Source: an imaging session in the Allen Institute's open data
# After the picture has gone: late firing and a drifting eye in mouse visual cortex

In this patch of primary visual cortex, most of the cells that clearly prefer one familiar picture fire after it has left the screen. The picture is up for a quarter of a second. Of 84 cells with a clear favourite, 52 do most of their firing in the blank interval that follows, each at its own delay.

The mouse supplied two experiments that nobody had planned. It abandoned its task after ten minutes, and the cells went on reporting the pictures as accurately as before. Its eye also drifted one way and flicked back every few seconds for the whole session, and this small movement doubled or halved the responses of many cells. What these neurons said depended much on where the eye pointed and whether the legs moved, and little, on average, on whether the animal was still trying.

## The circuit and the experiment

The 354 cells lie 175 micrometres deep, in layer 2/3. They are excitatory neurons of the kind that combines input from layer 4, from neighbours and from distant areas, and sends the result to higher visual cortex. Local inhibition keeps their firing sparse.

The cells carried the calcium indicator GCaMP6s, which brightens with firing and here faded over about 1.7 seconds. A rising trace therefore marks firing, and a falling one mostly marks its aftermath. Responses are given as percentage changes in a cell's fluorescence, after discounting the glow of the surrounding mesh of axons and dendrites, the neuropil.

The mouse, a male of 202 days, was head-fixed on a running disc. For an hour, one of eight natural images flashed for 250 ms, with 500 ms of grey between flashes. The image changed 300 times. Five changes brought free water, and the rest paid only for a prompt lick. On 189 occasions a flash was left out. The animal had seen these images in 61 earlier sessions. Five minutes of grey screen came before and after the task, and ten showings of a 30-second film closed the session.

## Most image cells fire in the gap

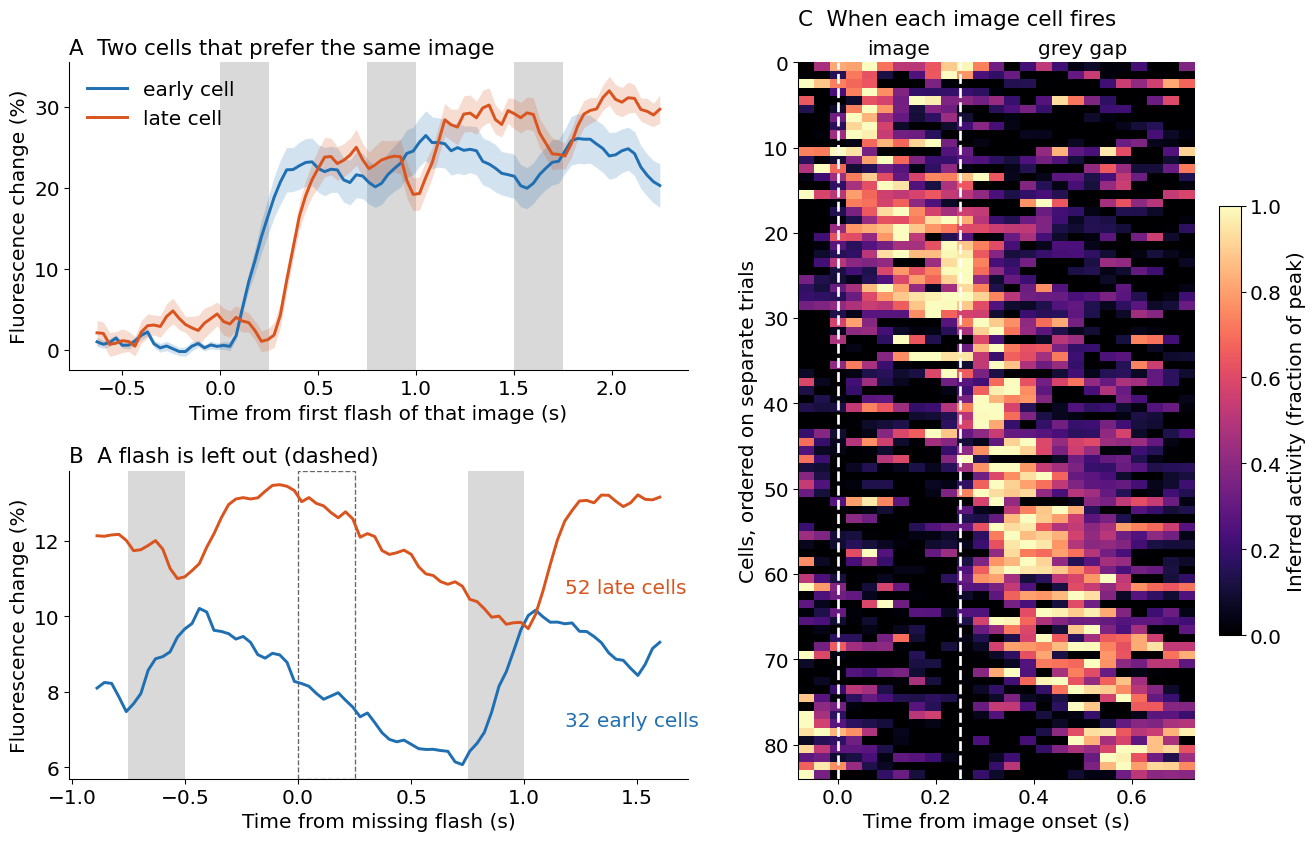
*Grey bars in A and B mark flashes. In C, each row is one cell responding to its preferred image.*

Eighty-four cells, 24% of the population, preferred one image reliably and by more than 3% in fluorescence. These are called image cells below. Only about 20 exceeded 10%. Their tuning was narrow: in 59 of the 84, no second image gave even half the best response. Every image had between 8 and 14 such cells.

Thirty-two early cells had delivered half their response by a median of 0.19 s, with the image still showing. The 52 late cells passed that point after 0.3 s, at a median of 0.44 s. About a third of them took longer than half a second. The two groups are parts of a continuum that spans nearly the whole cycle from one flash to the next. A cell kept its place in this order across separate sets of trials (correlation 0.85). All eight images had both early and late cells, and the two kinds were intermingled in the tissue.

Neither a faulty clock nor a slow indicator explains the delay. A trace of screen light reached the microscope and marked each flash to within one 32 ms frame of its recorded time. The fastest cells responded within 0.1 s, and allowing for each cell's own rate of fading left the order intact. In 37 late cells, fluorescence was still falling from the previous flash while the preferred image was up, and rose only afterwards.

The late phase names the image at least as well as the early one, using different cells. On the first flash of a new image, the rise in activity during the flash identified it 45% of the time, and the rise in the next quarter second did so 48% of the time, where chance is 12.5%. A readout built for the first phase scored only 17% on the second. The early pattern thus hands over to a new one.

## Most late firing follows the last image

A cell that fires between rhythmic flashes might be anticipating the next one. Most late cells were not. When their preferred image appeared for the first time after a run of another image, they gave their full response at once, a median of 1.05 times the response to later repeats. When an expected flash was left out, the typical late cell dropped to roughly 13% of normal. Activity returned after the next real flash had ended. Such cells need the image itself, and they need no rhythm built up from its repetition. Early cells gave a new image about 1.3 times their usual response, although the difference between the groups was borderline.

The tail of the sequence behaved differently. About a third of the late cells, including most of those slower than half a second, kept more than half their usual activity through an omission. Across the population, about a dozen cells brightened through the lengthened gap, by up to 7% and mostly without much regard to which image was missing. About half of them were among the very latest image cells. These may fire whenever the screen has been blank for long enough.

The simplest mechanism for the rest is a response to the image's disappearance. When a dark patch returns to grey, that part of the retina sees a brightening, so the end of a picture resembles a brief showing of its negative. That would excite different cells, just as selectively. Rebound from inhibition, or reverberation within cortex, could add the longer delays. Other work has found a delayed, orientation-selective reactivation of mouse visual cortex hundreds of milliseconds after a flash (Funayama and colleagues, 2015). With only one flash duration, this session cannot separate a response to the end of the image from a long-delayed response to its start.

In the same task, Garrett and colleagues (2020) described excitatory cells as responding after image onset or sometimes after offset. Here the late kind is the majority. They also found that VIP interneurons, which release excitatory cells from inhibition, are suppressed by familiar images and ramp up between them. One guess is that this tilts excitatory firing towards the gap. Against it, they found only small differences in excitatory timing between familiar and novel images.

## The image code outlasts the animal's interest

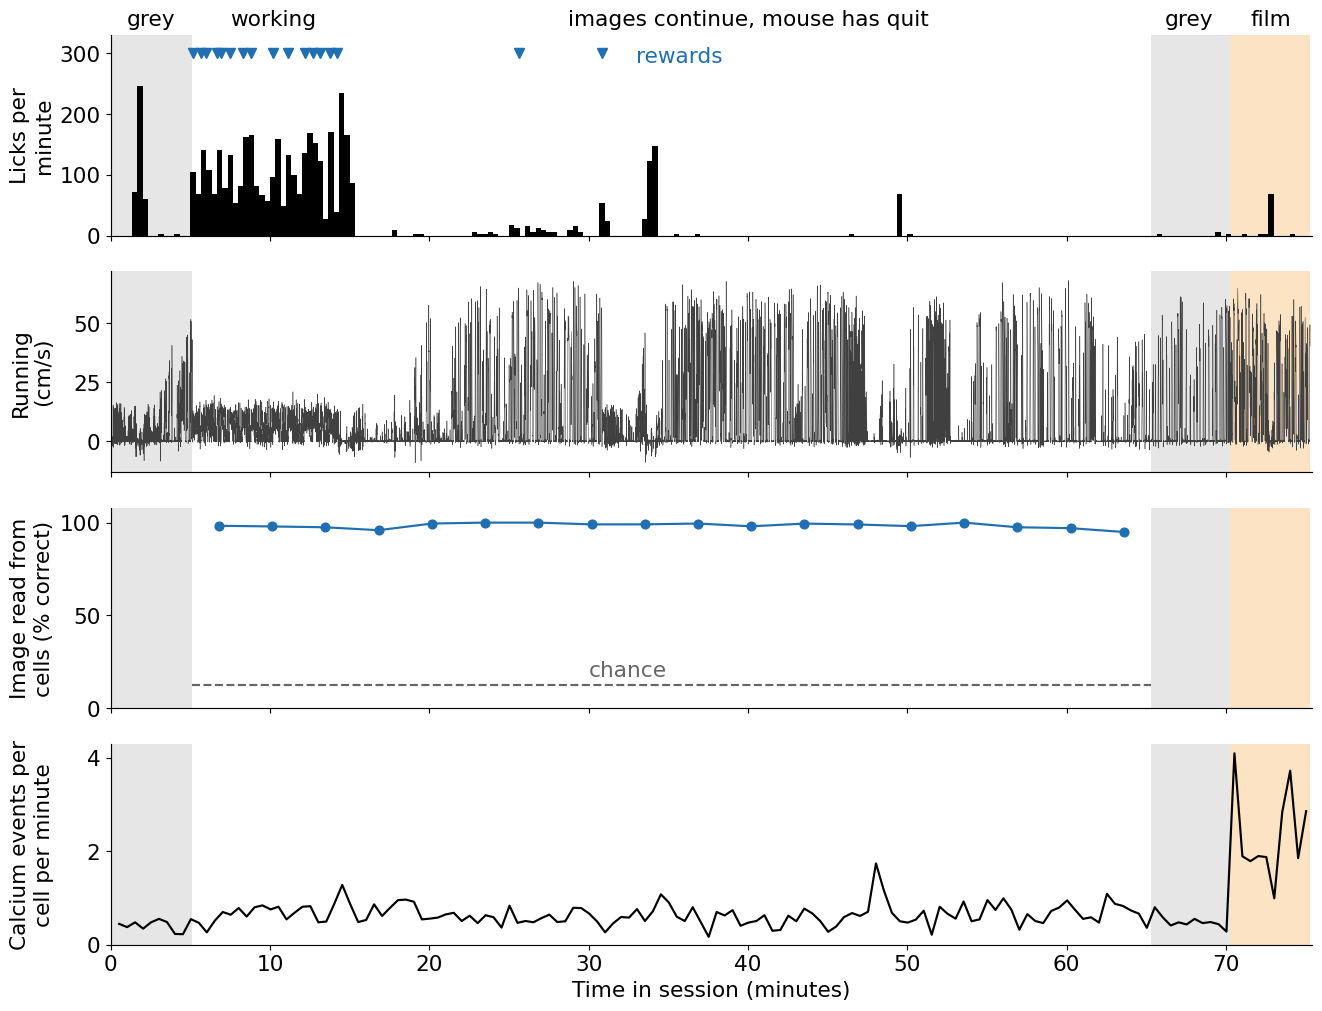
*Behaviour and population activity over the whole session. Image readout is for repeated flashes.*

For the first ten minutes of the task, the mouse worked eagerly and badly. It caught 10 of 14 scored changes, but spoiled 217 of 238 trials by licking too soon. Then it stopped, and answered only 2 of the remaining 281 changes. It did not grow drowsy. After a few quiet minutes it took to sprinting in short bursts that typically peaked above 50 cm/s, and its pupil area was 57% larger in the last ten minutes of the task than in the first.

The cells reported the image as accurately as before. From the fourth flash of an image onward, their activity identified it on 98% of held-out flashes, both while the mouse worked and after it quit. By the end of the gap after a new image's first flash, accuracy was 74% for the few changes in the working period and 77% afterwards. The median image cell responded 0.94 times as strongly during work as later, which is no reliable difference. Individual cells often differed twofold in either direction, but the working period held at most five runs of any image.

One signal did shrink. An image change raised the neuropil by 3.2% during work and 0.8% afterwards, against 0.2% for a repeat. That looks like attention, but unchanged flashes that drew a mistaken lick raised it by 2.4%. Much of the extra signal therefore goes with the act of responding.

This patch of cortex still identified the images that the mouse ignored. The failure probably lay downstream, where a visual signal is given value and turned into action. Because the mouse discriminated poorly even while working, a more attentive animal might show effects that this one did not.

## Movement raises activity without advance notice

Running strengthened the response to the preferred image in 60 of the 84 image cells, by a median factor of 1.4 across all of them once eye position was allowed for. It hardly altered their timing: 70% of their summed response fell after the image at rest, and 66% during sprints. Such amplification is well known in mouse visual cortex and is usually attributed to neuromodulators and reduced local inhibition.

The cells gave no detectable warning of a sprint. Before 186 starts from rest, none changed its activity reliably in the last 0.4 s. Once the mouse was moving, the neuropil rose by 2.7%, and 14 cells rose by more than 2%.

Licks seemed at first to be different. Before 65 bouts of licking that no image change had prompted, the neuropil began to rise about 0.35 s ahead of the first lick, and a dozen or more cells rose slightly too. But the disc started or sped up at the same moment. This mouse stepped as it went to lick, in 97% of those bouts, so the apparent preparatory signal most likely reports a movement already under way. Its successful licks came a median of 0.49 s after a change. Much of the late cells' firing would arrive too late to have triggered them.

## A drifting eye changes which cells answer

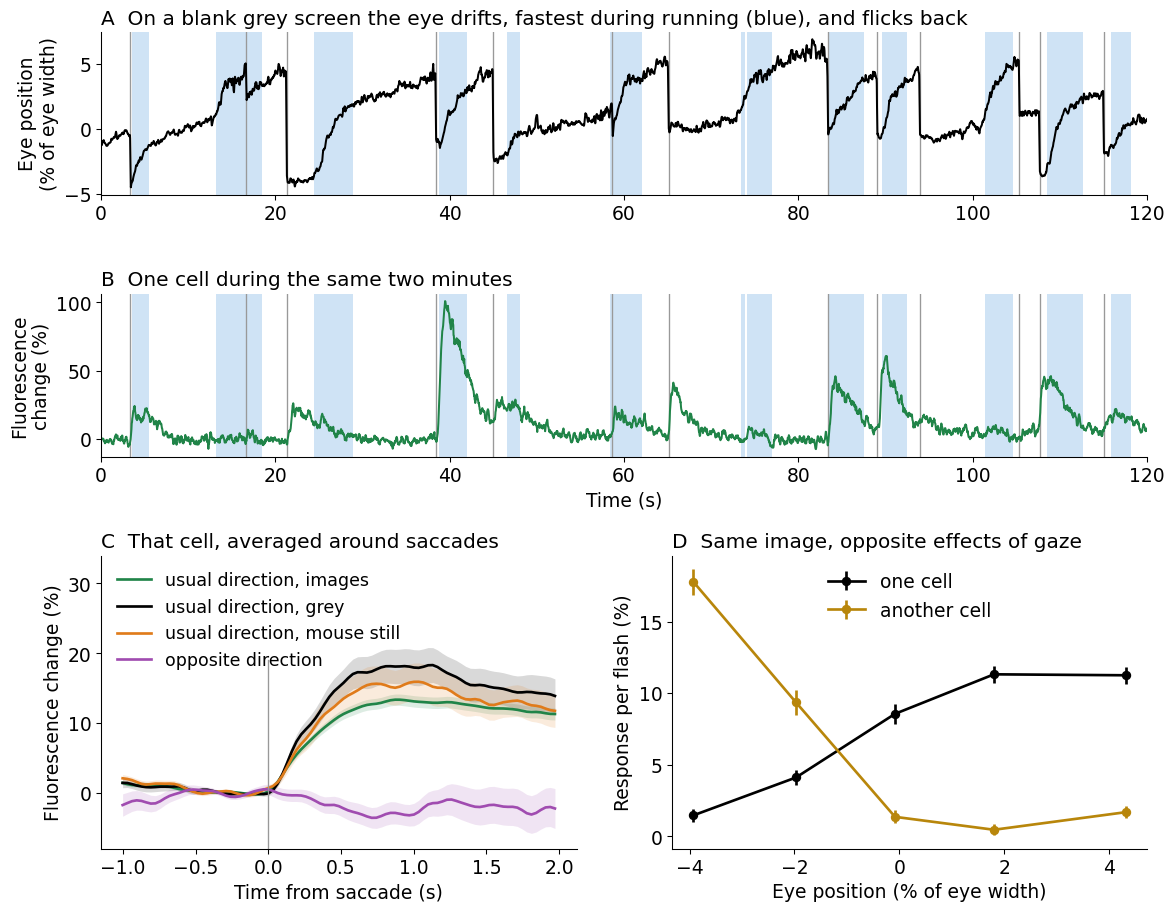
*In A and B, vertical lines mark saccades and blue bands mark running. D shows two other cells that share a preferred image.*

The eye traced a sawtooth. Of 578 horizontal saccades, the quick jumps of the eye, 540 went the same way, typically 7 s apart. In 98% of the longer intervals between them, the eye crept back in the opposite direction. The pattern held during images, film and blank grey. Pooled over 818 other Allen Institute sessions, saccades divide about 53 to 47 between the two directions (King and colleagues, 2023), though pooling could hide individual biases.

The sawtooth was tied to the legs. The drift was about four times faster during sprints than at rest, and nearly half of the usual saccades came as the mouse set off. Running on a disc follows a curve, so the eye may be compensating for a turn that the fixed head never makes. A small imbalance in gaze holding could also contribute. Both are guesses.

A typical saccade moved the pupil by only 4% of the eye's width, probably a few degrees. Yet in 49 of the 84 image cells, the response to the preferred image depended on eye position. Across all image cells, responses on held-out trials were 2.3 times larger in the favourable third of positions than in the unfavourable third, nearly two saccades away. Gaze also shifted slowly over the hour, but the sawtooth alone gave a 1.9-fold difference.

Twenty-four cells favoured one side and 25 the other, which a general change in arousal would not produce. The dependence survived allowance for running, pupil size, elapsed time and sideways brain motion. It also all but vanished when other images were showing, so it is tied to the cell's own picture.

The likely cause is geometric. Each cell views a small part of the scene, and the drift carries its preferred feature into or out of that window. Some of what would pass for trial-to-trial noise in such a cell may be a faithful report of a shifted retinal image. The population largely absorbs the shift, since some cells gain as others lose. A readout built at one extreme of gaze still named the image 83 to 92% of the time at the other, down from 98%.

## A few cells report the saccade itself

Fourteen cells brightened reliably, by more than 1%, after saccades in the usual direction. Their median response was 1.3% during the images and 1.9% in front of blank grey. Running often began at the same moment, but a response of about 1% remained when the mouse stood still. The median was near zero for the rare opposite saccades, which were twice as large and more often made on the move. Leaving aside the strongest cell, the population pattern evoked by usual saccades was moderately similar with and without images (correlation 0.54) and unrelated to the pattern for opposite saccades (−0.1).

That strongest neuron stood far above the rest. It rose by about 11% after a usual saccade, responded to two thirds of them, and dipped slightly after opposite ones. On the grey screen, its trace is nearly a record of the eye's flicks. The same cell also preferred one image, fired very late in the gap, brightened during omissions and responded half as strongly to sprint starts without a saccade. Signals about the scene and about the animal's own movement converge on this single neuron.

Miura and Scanziani (2022) showed that visual cortex receives a non-visual, direction-specific saccade signal from the pulvinar nucleus of the thalamus. That input is a plausible source here. The screen's edges still sweep across the retina during a saccade on grey, however, so a visual contribution remains possible.

## The film wakes many more cells

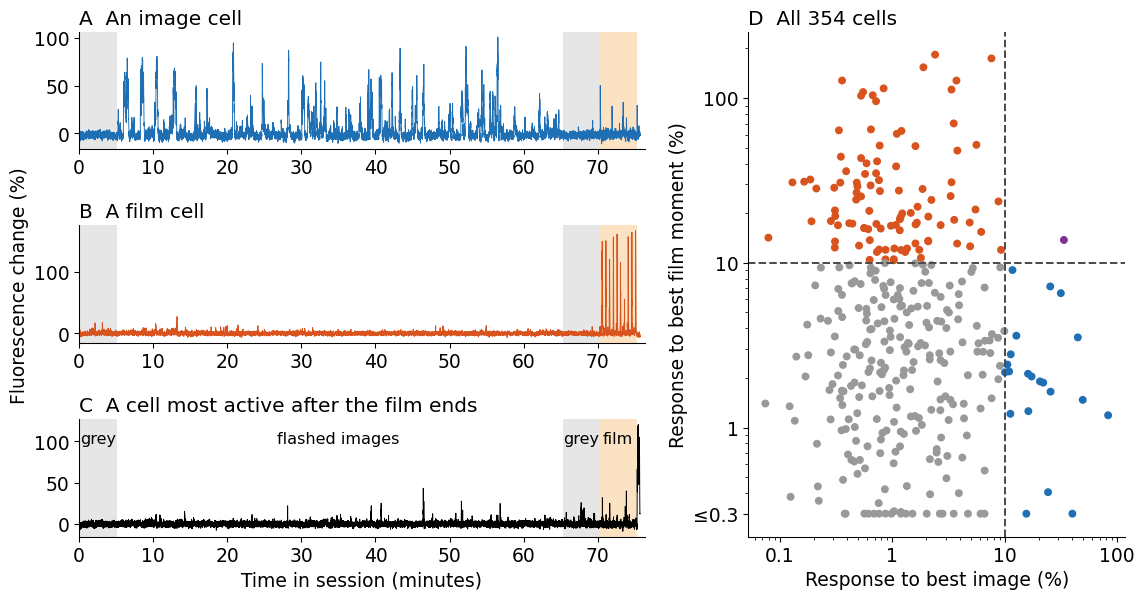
*Three cells across the session, and every cell's best image response against its best film response. Dashed lines mark 10%.*

The familiar images raised overall activity only modestly. Cells produced 0.65 detectable calcium events per minute during the task, against 0.40 and 0.49 on the grey screens. The film raised the rate to 2.4. In its five minutes, 234 cells gave at least one transient above 25%, compared with about 125 in a typical five minutes of images and 128 in the final grey period. About 60 of those cells had not done so once in the whole hour of the task.

Running contributed without explaining the difference. The film doubled the task's event rate when the mouse was still and quadrupled it when the mouse ran. The gap also remained at matched pupil size.

About 100 cells responded by more than 10% at a repeatable moment of the film. Of the 20 or so strongest image cells, only one or two were among them, depending on how responses are averaged, where chance would give six. This separation applies mainly to the strongest responders. With the bar lowered to 3%, 40 cells answered both, close to the 46 expected by chance.

The quietness of this layer during the task thus largely reflects what it was shown. A film offers motion and many more patterns than eight stills, and so has more chances to match a narrowly tuned cell. Familiarity may contribute too, since familiar images evoke less excitatory activity than novel ones (Garrett and colleagues, 2020). The session cannot separate these causes.

## Cells with no clear answer to anything shown

A third of the cells, 116, reached a reliable 3% for neither images nor film. Most had a faint image preference, small enough to be leftover neuropil signal. They were not inactive: 108 produced at least one transient above 25% at some time, and 43 produced one above 50%. Cells that never fire are easily missed by this kind of imaging, so the true unresponsive share may be higher.

The last 23 seconds of the recording hint at what a few were waiting for. After the film ended, the screen apparently went dark, for stray light fell and the pupil's area more than doubled. Twelve cells averaged more than 20% above baseline over that stretch, and several reached their highest level of the entire session. No more than three did so in any equal stretch of the preceding grey period, although the images and film at times drove nine or ten as hard. Five of the twelve belonged to the unresponsive group, about its share of the population.

This happened once, with no record of running, so darkness and startle cannot be told apart. It fits the rest of the session, though. Many of these neurons appear to have narrow conditions for firing, such as the end of one picture, one position of the eye or one moment of a film, and an hour of eight images meets few of them.

